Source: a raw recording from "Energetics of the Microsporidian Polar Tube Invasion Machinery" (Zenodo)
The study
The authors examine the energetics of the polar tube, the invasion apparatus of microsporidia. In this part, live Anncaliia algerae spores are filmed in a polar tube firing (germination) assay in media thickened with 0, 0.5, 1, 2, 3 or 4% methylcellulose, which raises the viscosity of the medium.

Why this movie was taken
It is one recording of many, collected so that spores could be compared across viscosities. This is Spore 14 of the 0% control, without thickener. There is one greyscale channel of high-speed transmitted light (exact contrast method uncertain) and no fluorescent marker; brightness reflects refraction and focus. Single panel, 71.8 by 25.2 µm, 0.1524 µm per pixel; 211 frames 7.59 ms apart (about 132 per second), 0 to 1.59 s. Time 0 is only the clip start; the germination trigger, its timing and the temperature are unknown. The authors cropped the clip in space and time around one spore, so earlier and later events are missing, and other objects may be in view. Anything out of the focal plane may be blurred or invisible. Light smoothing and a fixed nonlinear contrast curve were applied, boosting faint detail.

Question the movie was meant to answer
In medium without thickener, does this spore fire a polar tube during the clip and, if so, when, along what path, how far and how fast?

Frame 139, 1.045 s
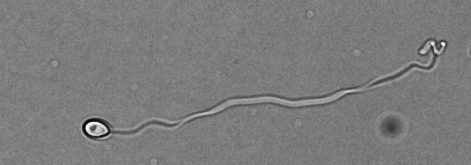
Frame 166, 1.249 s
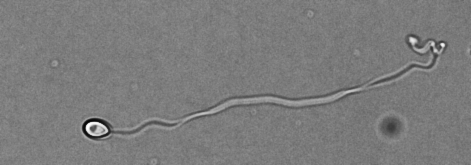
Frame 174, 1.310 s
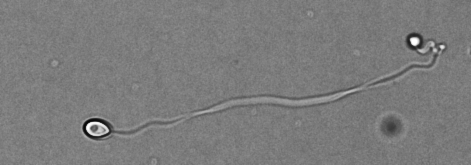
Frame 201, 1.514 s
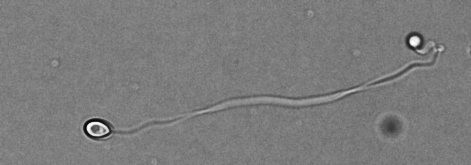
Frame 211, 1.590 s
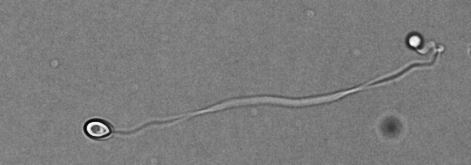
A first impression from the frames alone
Spore interior reorganises in step with droplet release at the far end of the tube. Seen: the patch is angular at 1.249 s, rounder at 1.272 s, and a larger, smoothly outlined disc by 1.31 s, just as the droplet forms at the other end of roughly 65 µm of tube. Particles hold focus in this interval. Established: the posterior vacuole is thought to expand and push out contents. Inference: a substantial share of displaceable contents may still have been in the spore until about 1.25 s, held as a pressurised column that moved all at once when the tip opened. This argues against cargo slowly filling the tube and then simply dripping out.

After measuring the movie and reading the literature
Spore interior grows just after cargo burst begins
In one microsporidian spore (1 of the 5 filmed with a release, the only one clear enough to judge), a dark body inside the spore starts to grow about 25-45 thousandths of a second after cargo begins to burst from the far end of the tube, and does most of its growing after the fastest part of the burst.

First, what was not shown. The ordering below rests on one spore. Of four other movies with a release, none repeats it cleanly, and nothing is labelled, so the identity of the patch and the cause of its growth are untested.

A fired spore has extended its tube and paused; at about 1.25 s its cargo bursts from the far end as a droplet. The first reader saw the dark patch inside the spore reorganise in step and inferred that much of the cargo was still there and moved all at once.

The change is real in this movie. Patch area sits near 0.781 +/- 0.014 um2 over frames 146-164, apart from a slight creep, and reaches 1.38 um2 at the end. Three thresholds agree, and rounding is modest. It follows release closely but is not in step. Droplet onset is frame 164, patch onset 170; half-changes are 167 and 179. A two-line fit shortens the onset lag to 27 ms. The droplet's bright area, which saturates less, reaches half at about frame 171 and grows to the end. So most patch growth follows the fastest phase of release, but not all outflow or swelling.

Could imaging produce it? The view is one focal plane, smoothed and with a nonlinear contrast curve; the authors' crop ends before the patch stops growing. Thresholded area is not volume. Static objects and outline show no matching step, but a 0.16 um recoil allows slight tilt, and a wall dimple seen face-on could look the same.

The tube loses contrast at the burst. In the main movie this moves tipward over 4-24 um, yet the first 4 um and the distal part do not fit. It is clear in Spore 5, slight in Spore 8, and not seen in Spore 10. My inference is a loaded tube discharging, with some material still following from the spore. That keeps part of the first reader's idea; 'all at once' is not supported, and the share left in the spore is unmeasured. Whether the near-spore tube dims before the patch grows is unresolved.

Other movies: focus explains the patch in Spore 5; Spore 3 grows before any obvious droplet, amid drift; Spore 10's spot fades and Spore 8 has none; Spore 2, without release, only creeps.

The nearest paper, PMC10942582, already has vacuole enlargement and abrupt two-stage expulsion, from fixed endpoints and nuclear tracking. What is left is the live order in one spore. A 2015 report of live vacuole expansion could not be opened.

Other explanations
1) First reader's version, a substantial share in the spore moving all at once as a pressurised column: for, onsets within 50 ms, the near-spore tube stays dense for several frames after opening, and slow droplet growth continues with the patch; against, the patch is only 11-20% changed when the droplet is 77-87% (signal) or 45-63% (bright area) done, and the tube visibly loses signal it already held. How much cargo remained in the spore was not measured. 0.2.
2) Wall buckling or bubble growth seen face-on as a dark disc (both proposed by the authors): for, 88% of germinated spores buckle in their fixed material; against, no step in outline, and growth follows droplet onset. An en-face dimple is not excluded. 0.13.
3) Tilt or focus change from recoil as the tube slackens: for, the 0.16 um recoil has a similar time course and focus mimics patches in Spores 5 and 3; against, outline, axes and static objects are nearly steady while area rises 1.77-fold. 0.12.
4) Coincidence with slow interior change: for, Spore 3 grows before visible release, Spore 2 creeps without one, and a small creep precedes release here; against, the sharp rise after f170. 0.05.

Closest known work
Nearest: PMC10942582 (opened), same species and dataset. Same: vacuole enlarges, expulsion is abrupt and two-stage. Left as new: only the order in one live spore, droplet onset before interior growth. PMC7526891 (opened): same species; elongation, static phase 790 +/- 360 ms, cargo emergence; nuclei leave the spore about 500 ms after firing and pause in the tube in all seven of their movies; spore interior not timed in the passages read. PMC10931468 (opened): V. necatrix, cargo-filled tubes over 120 nm, empty ones under 120 nm; static snapshots. PMC10865828 (opened): N. bombycis TEM, vacuole gradually expands, presses content into the tube and stays behind; opposite implied order. PMC10381864 (opened): review, vacuole swelling as driver. Troemel and Becnel 2015, cited for live vacuole expansion in Edhazardia aedis: not found in search, not opened, and may already show the timing.

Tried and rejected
Patch change in Spore 5, 1%: rejected as focus, since the unfired neighbour changes too from f263. Spore 3, 3%: rejected as a clean test, neighbour dark area 265 to 158 px. Spore 8 kymograph first strayed onto other spores, repeated over 11 um. Front fits over 6-30 um in the main movie (rho 0.29) and in Spore 10 (rho 0.07) fail as single fronts. Droplet-volume budget and the share of cargo left in the spore: abandoned, because the droplet radius depends on the diffraction edge chosen (about 0.8-1.5 um) and water uptake is unknown. My first draft said the burst was over by f174; withdrawn, since the droplet's bright area grows to the end. Tests that cannot be run here: vacuole and nuclear labels, refocused or 3D view, raw intensities.

